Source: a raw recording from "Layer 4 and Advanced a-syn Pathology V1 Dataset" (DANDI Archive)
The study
Alpha-synuclein preformed fibrils, which seed Lewy-like aggregates, were injected into mouse primary visual cortex (V1). Neuronal calcium was then imaged in vivo, in layer 4 (Scnn1a-Cre:GCaMP8s mice, 3-6 months after injection) and at a late stage (Thy1-jRGECO1a mice, 11-13 months).

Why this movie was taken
It is one of many runs, spontaneous or with visual stimulation, collected to follow V1 activity. This is a spontaneous run in a live Thy1-jRGECO1a mouse, 12 months after injection; whether it received fibrils or was a control is not stated. Two-photon imaging of jRGECO1a, a red calcium indicator in excitatory neurons that brightens when they fire; it does not label aggregates. Left: fluorescence, fixed contrast. Right: same field, dF/F above each pixel's 30th percentile in this clip, black 0% to white +25%; fine speckle is noise, embossed edges are tissue motion. Clip 0-59.6 s, 150 frames, 0.4 s apart: raw frames 1230-1829 of 3000 (10 Hz), 4 averaged per frame, so brief events are blurred. Rigidly aligned (largest shift 3 px), smoothed in space and time; bleaching not corrected. Scale not recorded; the picture may be rotated or mirrored. The excerpt was not chosen for its content and may be uneventful.

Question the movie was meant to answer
Does fluorescence change during this minute without a recorded stimulus, and if so where, when, and in single spots or across the field?

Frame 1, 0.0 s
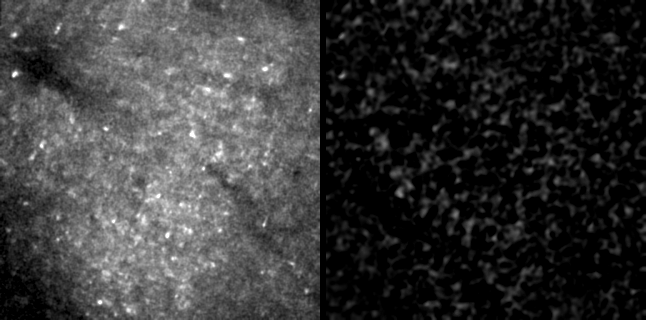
Excitatory neurons of mouse visual cortex fill this field, seen through the jRGECO1a they express under Thy1. When such a cell fires, calcium enters through voltage-gated channels, binds the indicator and brightens it quickly; pumps and exchangers then clear the calcium. In Thy1-jRGECO1a visual cortex the signal halves in only about 0.1-0.2 s once firing stops (PMC6181368), so brightness held for a second or more points to continued spiking. Few cell bodies stand out. Most of the light comes from a grainy felt of neuropil, probably dendrites and axons too fine to separate, so a shared rise here would report the summed activity of many processes. The dark oblique bands are probably blood vessels, which exclude the indicator and shadow tissue beneath them. The small bright spots could be bright processes or small somata, but jRGECO1a accumulates in lysosomes (PMC4846379), and autofluorescent lysosomal pigment builds up with age in neurons, glia and vessel cells (PMC10067636), so brightness alone does not mean activity.

Without a recorded stimulus, any activity would come from ongoing cortical and thalamic drive, often tied to arousal or movement. Alpha-synuclein pathology could alter that drive, but this animal's treatment is unknown and aggregates are unlabelled.

At this moment the network looks near its baseline: dF/F shows only weak, scattered speckle close to noise, with no convincing active cell and no field-wide rise, and the bright spots mostly have no matching dF/F signal.

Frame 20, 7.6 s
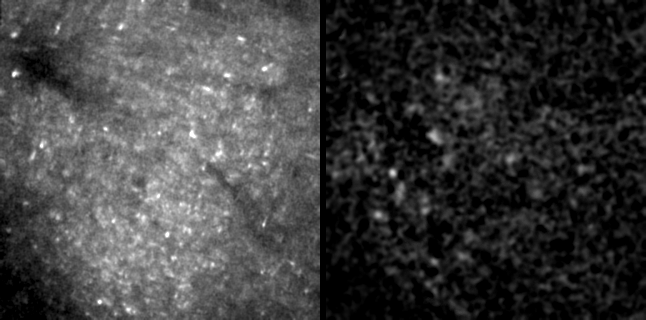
Individual neurons or their processes are now firing sparsely and at different times. The clearest is one small site near the lower edge, beside a steadily bright spot: it lit up by 1.2 s, stayed bright at 2.4 s, had faded by 4.0 s, and was active again, more weakly, from 6.0 to 7.2 s. This on-off pattern in one fixed place fits repeated bursts of spikes, with calcium cleared between them. Other compact sites, mostly in the half of the field around and below the larger vessel, brighten in turn; one seen at 5.2 s is bright again now, and another, farther from that vessel, briefly matches the lower-edge site at 6.8-7.2 s. They are too small to tell a soma from a dendrite or bouton.

From 6.4 s a faint, wider rise covers the central neuropil, with a streak beside the large vessel; it peaks at 6.8 s and partly subsides by 7.6 s. It could be a brief shared input. It is only a few percent, but the steadily bright spots keep their contrast through it, so a change of focus is the less likely cause. Most resting bright spots remain unchanged, consistent with many being non-signalling deposits.

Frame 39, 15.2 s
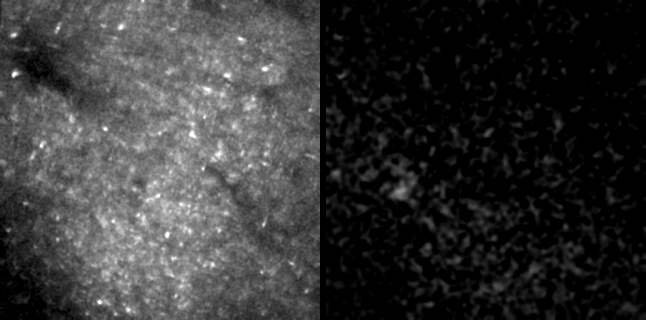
Sparse firing continues, and one spot in the neuropil below the larger vessel now stands out as repeatedly active. It is weakly bright at 7.6 s, flares into a compact round signal at 8.4-8.8 s while its surroundings are quiet, and is gone by 10.0 s. It returns faintly from 12.8 s and is now part of a wider, dimmer patch. One cell or dendrite probably fired a burst first; the patch suggests neighbouring processes have since joined it, perhaps through shared local input. The site near the lower edge also fires again, from 9.6 to 10.8 s.

The neuropil brightens weakly across much of the field at 11.2 s, falls by 12.8 s, rises less at 14.0 s and is low again now. Shared cortical drive could do this. The tissue does move, as embossed lines at 8.8 s show, but the neuropil was dim then, and the steadily bright spots keep their contrast at 11.2 and 14.0 s, so movement explains these weak rises poorly. The local flares are still safer evidence of spiking, because each stands out against its own surroundings.

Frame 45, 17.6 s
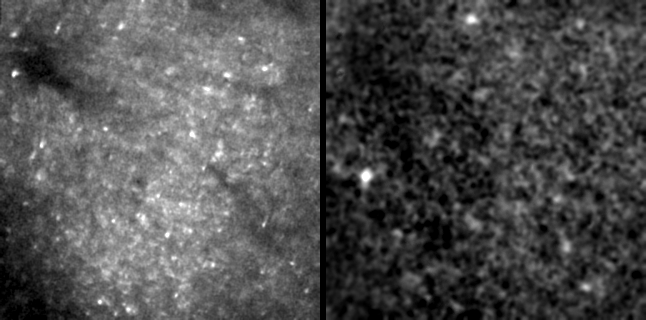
A group of neurons or processes in the neuropil below the larger vessel fires over about a second, then quiets. Several sites there brighten from 15.6 s, so overlapping onsets suggest a shared local input, though each keeps its own time course. The repeatedly active spot peaks at 16.4-16.8 s and is nearly gone by 17.6 s. The lower-edge site, now elongated like a short dendrite, peaks at 16.0-16.4 s and is lost by 17.2 s. Such fading fits spike bursts followed by calcium clearance.

A separate site at the field's upper edge starts at 17.2 s and strengthens. At 17.6 s a compact, round site, perhaps a small soma, appears beyond the fading group, and within 0.4 s the neuropil brightens by about 5% across most of the field. A common cortical input could do this. The steadily bright spots have lost only about 3% of their contrast, so a focal shift can be at most a small part of the rise so far, though it cannot be excluded as the reason the round site came into view.

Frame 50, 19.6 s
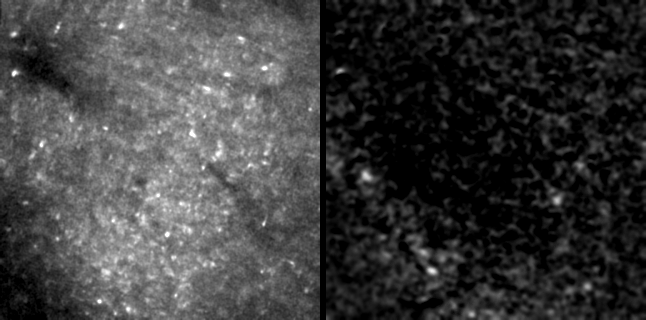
Several neurons or processes fire and fade on separate schedules while the surrounding neuropil signal falls. The compact round site peaks at 18.0 s and then fades stepwise, still faintly visible at 19.6 s. Such a decline lasts far longer than jRGECO1a needs to dim once spikes stop, so the cell probably kept firing at a falling rate.

The upper-edge site stays bright to 19.2 s and is only a trace at 19.6 s. At 18.4 s another site lights at the head of an oblique streak in the neuropil below the larger vessel. A point farther along becomes brightest by 19.6 s, far too slow for a spike travelling along a dendrite, so separate segments or tissue movement are likelier. A site beside the smaller vessel peaks briefly at 19.2 s.

The steadily bright spots blurred as the neuropil peaked at 18.0 s, losing about 9% of their contrast, so tissue moved during the rise. They had recovered by 19.2 s, before the neuropil made its sharp drop to 19.6 s. Reduced input is therefore a better explanation of that drop than a focal shift.

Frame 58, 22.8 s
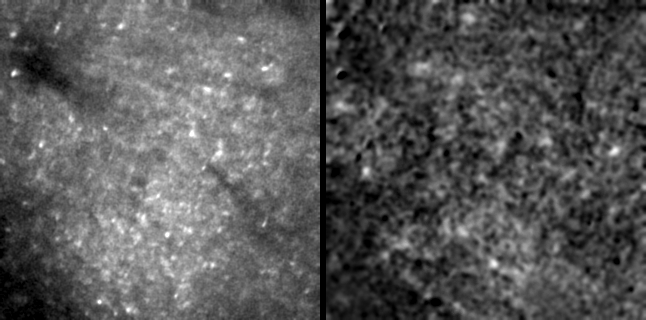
The neuropil stays quiet until about 22.0 s, while a few neurons or processes still fire one after another. The far end of the oblique streak holds its place from 19.6 to 20.0 s and is gone by 20.8 s, favouring a separate active segment over a signal moving along one process. From 20.4 s the lower-edge site is strongly bright again. Its brightest part first lies right beside the usual place, then at 21.2 s the signal is elongated across both, and it is weak at 21.6 s and gone by 22.4 s. This could be one short dendrite lighting unevenly or two touching processes; against a dark surround it is good evidence for another spike burst followed by calcium clearance.

The neuropil then brightens across nearly the whole field, modestly at 22.4 s and more at 22.8 s. A shared cortical or arousal-linked input could do this, but bright spots now look softer and carry dark crescents, so tissue movement accompanies it and may add to it. The compact round site that was active at 19.6 s returns too. It was already rising at 22.0 s, while the neuropil was still dark, so it probably fired.

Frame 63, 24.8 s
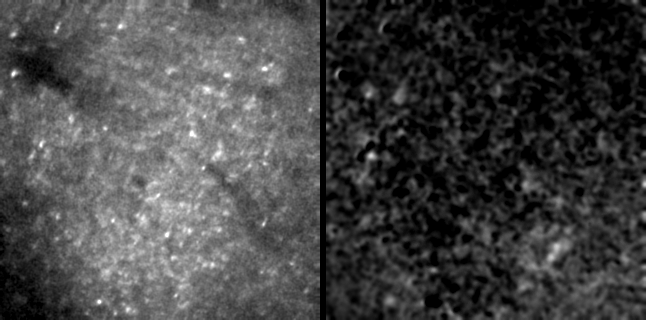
Three separate groups of neurons or processes fire within about a second, on top of the broad neuropil rise. The compact round site below the larger vessel, already bright at 22.8 s, strengthens by 23.2 s and holds to 24.0 s, as continued spiking would. A compact site at that vessel's lower margin starts faintly at 23.2 s, peaks at 23.6 s and fades through 24.4 s. Near the far end of the smaller vessel, another flares at 23.6 s; a neighbour joins it by 24.0 s, and the pair forms a short oblique row, perhaps two segments of one dendrite or adjacent processes. Close timing across the field suggests a common cortical input, though chance overlap is possible.

The neuropil stays raised until 24.0 s, weakens at 24.4 s and drops over most of the field by 24.8 s. Movement is strongest in the same second: steadily bright spots carry crescents and have lost about a fifth of their contrast at 24.4 s. The animal may have moved, which would blur the tissue and could also raise arousal and firing together. The paired sites outlast the start of the fall, then dim with it.

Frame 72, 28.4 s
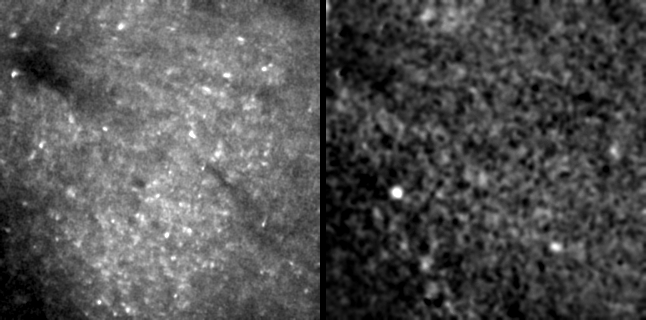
A few neurons or processes keep firing while the neuropil around them falls quiet and then recovers in two steps. At 25.6 s the signal is nearly absent from the upper and central field, and a third member of the group near the smaller vessel's far end, next to the earlier pair, is active at 25.2-25.6 s. The familiar lower-edge site then starts at 26.0 s, stays strong through 27.6 s with a bright extension beside it, and is almost gone by 28.0 s. Over a second and a half of brightness implies continued spiking. It is the clearest recurrent burster here, perhaps a dendrite or a cluster of processes.

As it fades, a compact round site below the larger vessel, faint at 27.2 s, becomes the strongest signal by 28.0 s and holds. It also appears in raw fluorescence, where nothing stood out at 24.8 s, and its surroundings stay dim, so a spike burst in a small soma or thick process is likely. One of the paired sites brightens again by 28.4 s.

The neuropil rises partly at 26.4-26.8 s and by about 5% at 28.0-28.4 s. The steadily bright spots stay within about 3% of their usual contrast throughout, so renewed shared input is likelier than focal drift.

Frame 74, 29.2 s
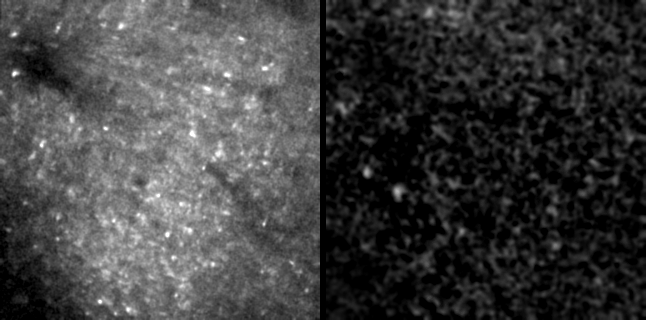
Calcium signals fall almost everywhere within about 0.4 s, probably as spiking stops and calcium is cleared. At 28.8 s the compact round site below the larger vessel and the active member of the pair near the smaller vessel's far end are still strong, and the neuropil has dimmed only a little. By 29.2 s both sites have lost about half their signal and the neuropil is dark across most of the field.

In Thy1-jRGECO1a cortex the signal halves in 0.1-0.2 s once firing stops (PMC6181368), so this speed needs no other cause, though separate bursts and the diffuse neuropil would have to end together, as a withdrawn common input could make them. The steadily bright spots do not dim over this step, so it is not mainly a loss of focus. The tissue does slip slightly sideways between 28.8 and 29.6 s, so some movement accompanies the fall.

Another site, at or very near the round one active at 17.6-19.6 and 22.8-24.4 s, brightens by 29.2 s as its surroundings dim, so it is probably firing again. Near the upper edge two sites, apart from the one seen at 17.2 s, brighten at 28.4-28.8 s and then weaken.

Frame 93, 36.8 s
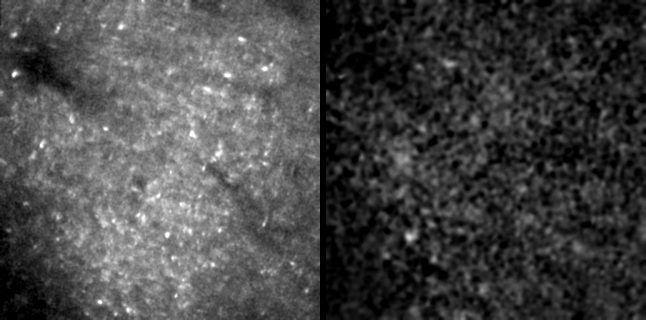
Neurons or their processes keep firing locally, while the neuropil signal swings between opposite parts of the field. At 29.6-30.8 s the familiar lower-edge site fires alone in a dark surround, and it is gone by 31.6 s, adding another burst to its record. The upper neuropil is dim at 30.4 s, the lower at 31.6 s, and the upper again, almost completely, at 35.6 s; broad rises of a few percent come around 32.4 and 36.8 s. The steadily bright spots keep their contrast in both halves through these swings, within about 6%, so tilt through the focal plane explains them poorly. Cortical input that waxes and wanes unevenly across the patch is likelier, though it is not shown directly.

A site nearer the lower edge flares at 32.8-34.0 s. Several sites below the larger vessel are bright together at 33.6-34.4 s, one at or near the earlier round site. They no longer stand out at 35.6 s, when a tighter group nearer the lower edge is active. The brightest member of that group, at the far end of the earlier oblique streak, is lost by 36.8 s, but a neighbour at the streak's head strengthens in place, so the members fire and clear calcium separately.

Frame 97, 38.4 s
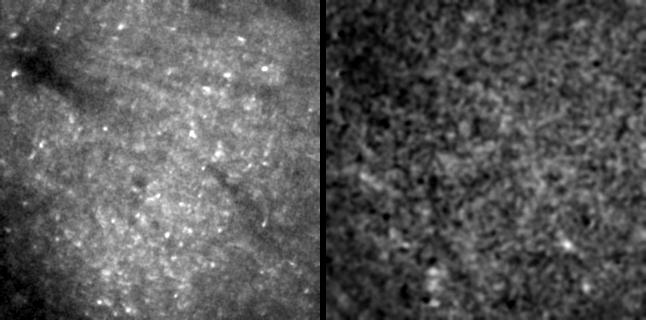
A small group of neurons or processes near the lower edge keeps firing while the rest of the field falls quiet. The neighbour that strengthened at 36.8 s is still active at 37.2 s, and other sites join it toward the edge. By 37.6 s the neuropil signal is low, yet five or so sites stay visible, including an oval one at or near the member that had faded by 36.8 s. Most fade by 38.0 s, but the oval site persists and is stronger at 38.4 s, when raw fluorescence also shows a brighter patch there. Staggered onsets and fading against a dark surround favour spike bursts, perhaps recruited by shared local input.

Between 38.0 and 38.4 s the neuropil brightens by about 5% across nearly the whole field. A common cortical input is the likelier cause, because the steadily bright spots and the smaller vessel have not clearly lost contrast. A compact site flares near that vessel's far end, where one was active at 25.2-25.6 s; it stands well above the general rise, so it is probably firing too.

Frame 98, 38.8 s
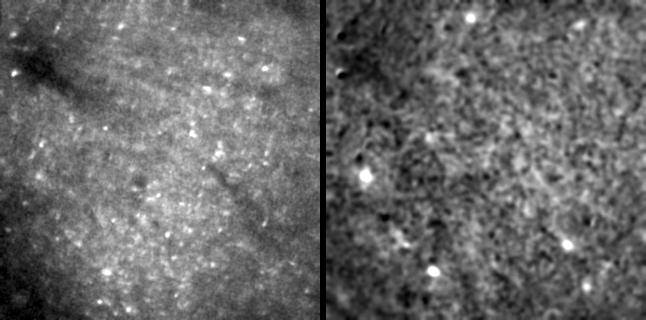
Neurons or processes spread across the field now brighten together, the most synchronous event so far. Within 0.4 s, strong compact signals appear at the upper edge, to the side below the larger vessel, near the lower edge and near the smaller vessel's far end, with a weaker one beyond that. These are the same places that were active during the broad rise at 17.6-19.2 s, and the pattern of compact signals now resembles that episode more than any other before it. A common cortical input, perhaps arousal-linked, could recruit the same distant cells twice. Most of these sites do not sit on steadily bright spots, and raw fluorescence also rises at the one below the larger vessel, so simple displacement of deposits is unlikely to explain them.

The site near the smaller vessel's far end strengthens in place. Near the lower edge, the oval site is stronger while its neighbours fade, so that group still clears calcium separately.

The neuropil reaches about 10% above its usual level, its highest so far. Shared input probably accounts for much of this, because the steadily bright spots have lost only about 4% of their contrast. Their crescents show some movement, so the same shift of plane in both episodes could also help bring the same cells into view.

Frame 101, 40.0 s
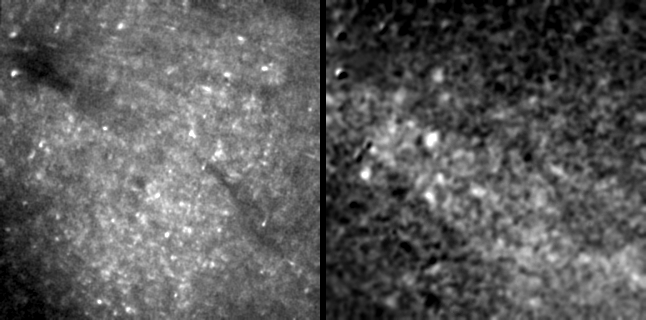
The apparent synchrony at 38.8 s breaks up into separate bursts, as neurons or processes clear calcium at different times and others begin firing. The site near the smaller vessel's far end is weaker by 39.2 s and lost by 39.6 s, the upper-edge site weakens at 39.6 s and is gone by 40.0 s, and the lower-edge oval stays strong until 39.6 s, then is mostly lost by 40.0 s. The site to the side below the larger vessel fades more slowly and is still visible.

Meanwhile a central site below the larger vessel, faint at 38.8 s, flares by 39.2 s and persists, while two neighbours above it rise together and fade by 40.0 s, perhaps through shared local input. A spot near the smaller vessel's near end gains a dark partner, so movement is likelier there.

By 40.0 s the neuropil is bright mainly in an oblique band, and dark above. The steadily bright spots had softened slightly at 39.2 s but are back near their usual contrast in both halves of the field, so patterned input, or firing that ends sooner in the upper field, is likelier than tilt through focus.

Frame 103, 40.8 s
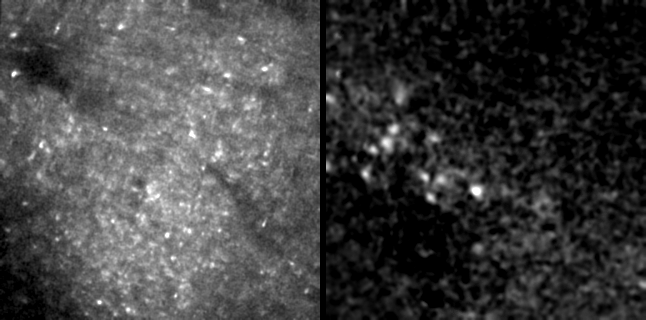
A cluster of neurons or processes below the larger vessel fires together, then outlasts the surrounding neuropil signal. By 40.4 s three sites in a short oblique row have brightened, several others are active nearby, and a compact site toward the field's centre, weaker at 40.0 s, has become the strongest. The central site that flared at 39.2 s fades as these rise, so the group includes both new bursts and older ones being cleared.

The neuropil band weakens at 40.4 s and is largely dark by 40.8 s, yet most of the cluster persists, only dimmer. The strongest site holds, and raw fluorescence there also looks brighter, which favours spiking. Shared local input could recruit the group. Because it lies along one end of the former band, and the steadily bright spots stay sharp as the band fades, the band was probably at least partly real input to this strip of cortex. One row member borders a steadily bright spot with a dark movement edge, so its activity is less certain.

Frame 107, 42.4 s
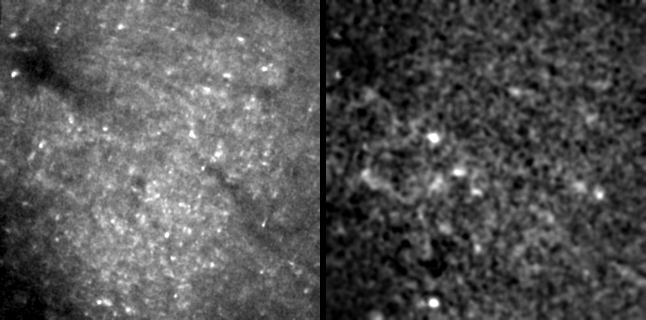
The cluster below the larger vessel shuts down, and after a brief lull other neurons or processes begin firing. At 41.2 s its members dim together with the neuropil over most of the field. The strongest one leaves a weak remnant to 41.6 s. The steadily bright spots stay sharp, so an end to spiking and calcium clearance explain the fall better than a focal shift.

The familiar lower-edge site is then the first to fire strongly. It is bright from 41.6 s while most of the field is still dark, and holds to 42.4 s, when raw fluorescence shows it as a distinct spot beside its steady neighbour. That is another good case of repeated bursting.

By 42.0 s the neuropil recovers broadly, reaching about 5% by 42.4 s. The central site that flared at 39.2 s fires again and is strong by 42.4 s; a second sharpens nearby, and a pair brightens across the smaller vessel. The bright spots have barely changed contrast, so shared input is the likelier recruiter. The pair's brighter member dims slightly as the others strengthen, which favours separate activity.

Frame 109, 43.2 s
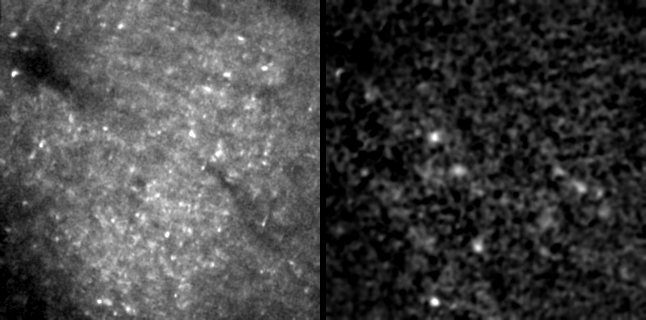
Several neurons or processes sustain their calcium signals while the surrounding neuropil falls quiet. The lower-edge site stays strong from 42.4 to 43.2 s, extending a signal that began by 41.6 s. That is long enough to mean continued spiking rather than one brief burst. The two sites above the former cluster hold through 42.8 s, then weaken but persist, while a smaller neighbour has already faded by 42.8 s. Between them and the lower edge, another site strengthens at 42.8 s and remains active.

Across the smaller vessel, the pair exchanges dominance: the member that led at 42.4 s fades as its partner strengthens by 42.8 s, and a third site in line with them becomes clearer by 43.2 s. Separate processes, or segments of one dendrite, could be active in turn; this is too slow for a propagating spike.

Most of the neuropil's drop comes between 42.8 and 43.2 s. The smaller vessel's contrast does not change and the steadily bright spots shift by only about 5%, so reduced shared input is the likelier cause, with slight tissue movement alongside it.

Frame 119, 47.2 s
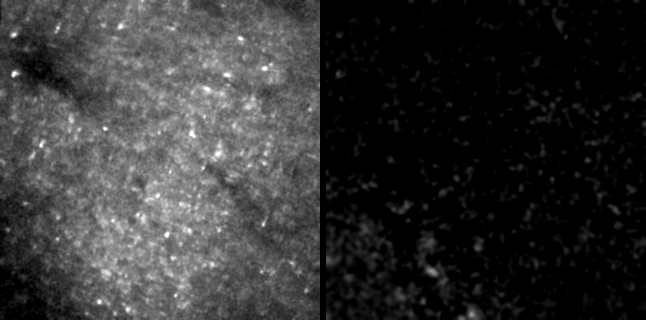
One process or small soma between the former upper pair and the lower edge keeps signalling longest, while its neighbours clear their calcium. It stays compact from 43.2 to 45.2 s, fades by 46.0 s, partly returns at 46.4-46.8 s and leaves only a trace at 47.2 s. Its duration favours repeated spiking, although the dip coincides with a dimmer field. The upper pair is gone by 44.0 s, and the lower-edge site is weakening then and lost by 45.2 s. At 44.4 s a different neuron or process flares nearer the larger vessel, with two weaker sites below that vessel, but the flare is brief.

By 47.2 s the neuropil signal is almost absent except toward the lower corner on the larger vessel's side, where an elongated site and another at the edge are active. The elongated one lies where the oval site was at 38.8 s and matches a brighter raw patch, supporting a calcium rise. The steadily bright spots are as sharp as usual in both halves of the field, so tilt through focus is an unlikely reason for the silence elsewhere; reduced cortical input is more likely.

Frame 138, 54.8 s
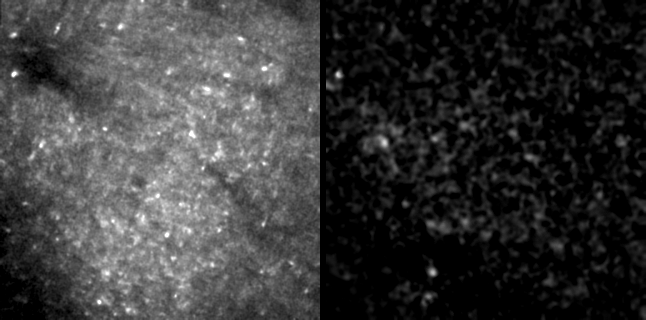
Three sites below the larger vessel, toward the lower edge, fire close together twice, so neighbouring neurons or processes may share a recurring local input. The middle one is the elongated site from 47.2 s, and the lowest is at the place of the familiar lower-edge burster. In the first episode the middle one leads at 47.2-47.6 s, the upper partner follows at 48.0 s and the lowest at 48.4 s. All three are lost by 49.6 s. They return in the same places in a different order: the lowest from 52.8 s, the upper at 53.2 s and the middle at 53.6 s. By 54.8 s the upper member is almost gone while the middle one persists. A single return of the tissue to one focal plane would not reverse the order, so the sites probably fire separately, and the steadily bright spots stay sharp in both episodes.

The neuropil is raised at 48.4 s, rises briefly again near 50.0 and 52.0 s, and is partly recovered by 54.8 s, with the lower corner near the trio now dark. A site in the oblique row of the 40.4 s cluster flares then within a dim halo, probably local activity; the edge signal sits on a steadily bright spot, so movement is likelier there.

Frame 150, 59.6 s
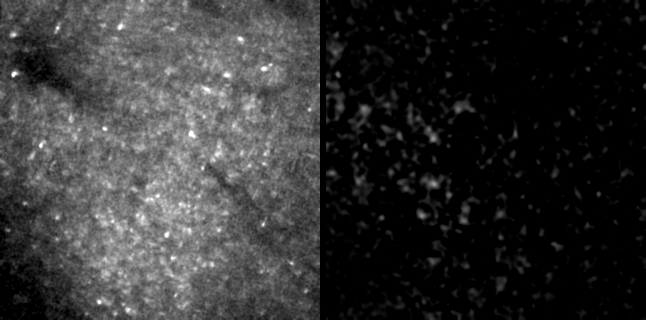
Neurons of the upper and central field brighten together in one short-lived episode, after which local firing resumes elsewhere. The flare below the larger vessel has faded by 55.6 s, and the trio's middle site by 56.4 s. The neuropil then rises at 57.2 s, by about 5% in the upper and central field and hardly at all in the lower, and is almost dark by 58.0 s. The tissue stays in register and the steadily bright spots stay sharp, so a shared cortical or arousal-linked input is the likelier cause. One compact upper site is already faint in the same place at 56.4 s, so it probably began firing before the rise.

The familiar lower-edge site stands out against the quiet at 58.0 s, persists to 58.8 s and is gone by 59.6 s, another burst. Two sites below the larger vessel, one the central site of 39-43 s, hold from 58.8 to 59.6 s within a weakly active patch.

Across the minute, compact staggered signals remain the best evidence of unstimulated firing. Many field-wide swings occurred with the bright spots still sharp and so are probably largely neural; around 18, 23-24.4 and 39 s the tissue also moved, and the neural share is less certain.

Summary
Excitatory neurons of mouse visual cortex report firing through jRGECO1a: spikes admit calcium, the indicator brightens, and the signal halves within a few tenths of a second once spiking stops. The field is mostly neuropil, probably fine dendrites and axons, with few recognisable somata. Near baseline at 0.0 s, it then showed sparse, staggered local activity. One lower-edge site burst repeatedly, at about 1-3, 6.4, 10, 16, 21, 27, 30.4, 41.6-44, 48.4, 53 and 58.4 s. Another, below the larger vessel, flared at 8.4-8.8 and 16.4-16.8 s. Activity was densest at 37-43 s: a lower-edge group, widely scattered sites together at 38.8 s in places also active at 17.6-19.2 s, a cluster at 40.4-40.8 s, and separate strong sites at 42.4 s. The neuropil rose and fell broadly throughout: about 8% up at 23-24 s, 10% at 38.8 s, nearly absent at 14.8, 47.2 and 58.0 s. Many swings occurred while steadily bright spots kept their contrast, so shared cortical input is a likely main cause; around 18, 23-24.4 and 39 s the tissue moved as well. By 59.6 s only weak patches remained, mostly below the larger vessel.

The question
Yes, fluorescence changes without a recorded stimulus, both in single spots and across the field. Local changes are clearest: compact sites start and fade separately, mostly below the larger vessel and near the lower edge, with others at the upper edge and around the smaller vessel (8.8, 16.0-16.8, 26.0-28.4, 37.6, 42.4-43.2 s). Broad rises occur at about 18, 22.8-24.4, 28.4, 32.4, 38.4-40, 42.4, 48.4 and 57.2 s, with falls at 19.6, 29.2, 41.2 and 58.0 s. Those at 28.4, 32.4, 42.4, 48.4 and 57.2 s came with little or no blurring of the bright spots, so they are probably largely neural; those near 18 and 23-24.4 s came with clear blurring and that near 39 s with slight blurring, and their neural share is uncertain. Coherent neuropil signals over at least 200 micrometres are known in mouse visual cortex (PMC5519560). Treatment is unknown, so nothing here can be assigned to alpha-synuclein.

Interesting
1. The lower-edge site is active about eleven times in the minute, at times elongated and alone in a dark field. It could be a dendrite or small cell prone to bursting. I am confident of recurrence, less of what the structure is. Faster imaging with a calcium-insensitive reference fluorophore and a z-stack would test this.

2. Groups of sites recur. Three neighbours fire at 47-49 s and again at 53-55 s in a different order, and widely separated sites active at 17.6-19.2 s return together at 38.8-39.2 s. This suggests shared input to separate processes. Confidence is moderate for the trio, lower for the scattered set, because the tissue moved in both of its episodes and the same change of plane could reveal the same cells. Sparse labelling with reconstruction, and correlations across all runs compared with time-shuffled data, would tell.

3. Many steadily bright spots show no convincing calcium transient. They may be lysosomal indicator (PMC4846379) or age pigment in neurons, glia or vessel cells (PMC10067636), both plausible in an old mouse, or inclusions with autofluorescence. Confidence is low to moderate, because one minute may miss rare firing. Spectral imaging, unlabelled age-matched mice, and later staining for LAMP1 and phosphorylated alpha-synuclein would separate these.

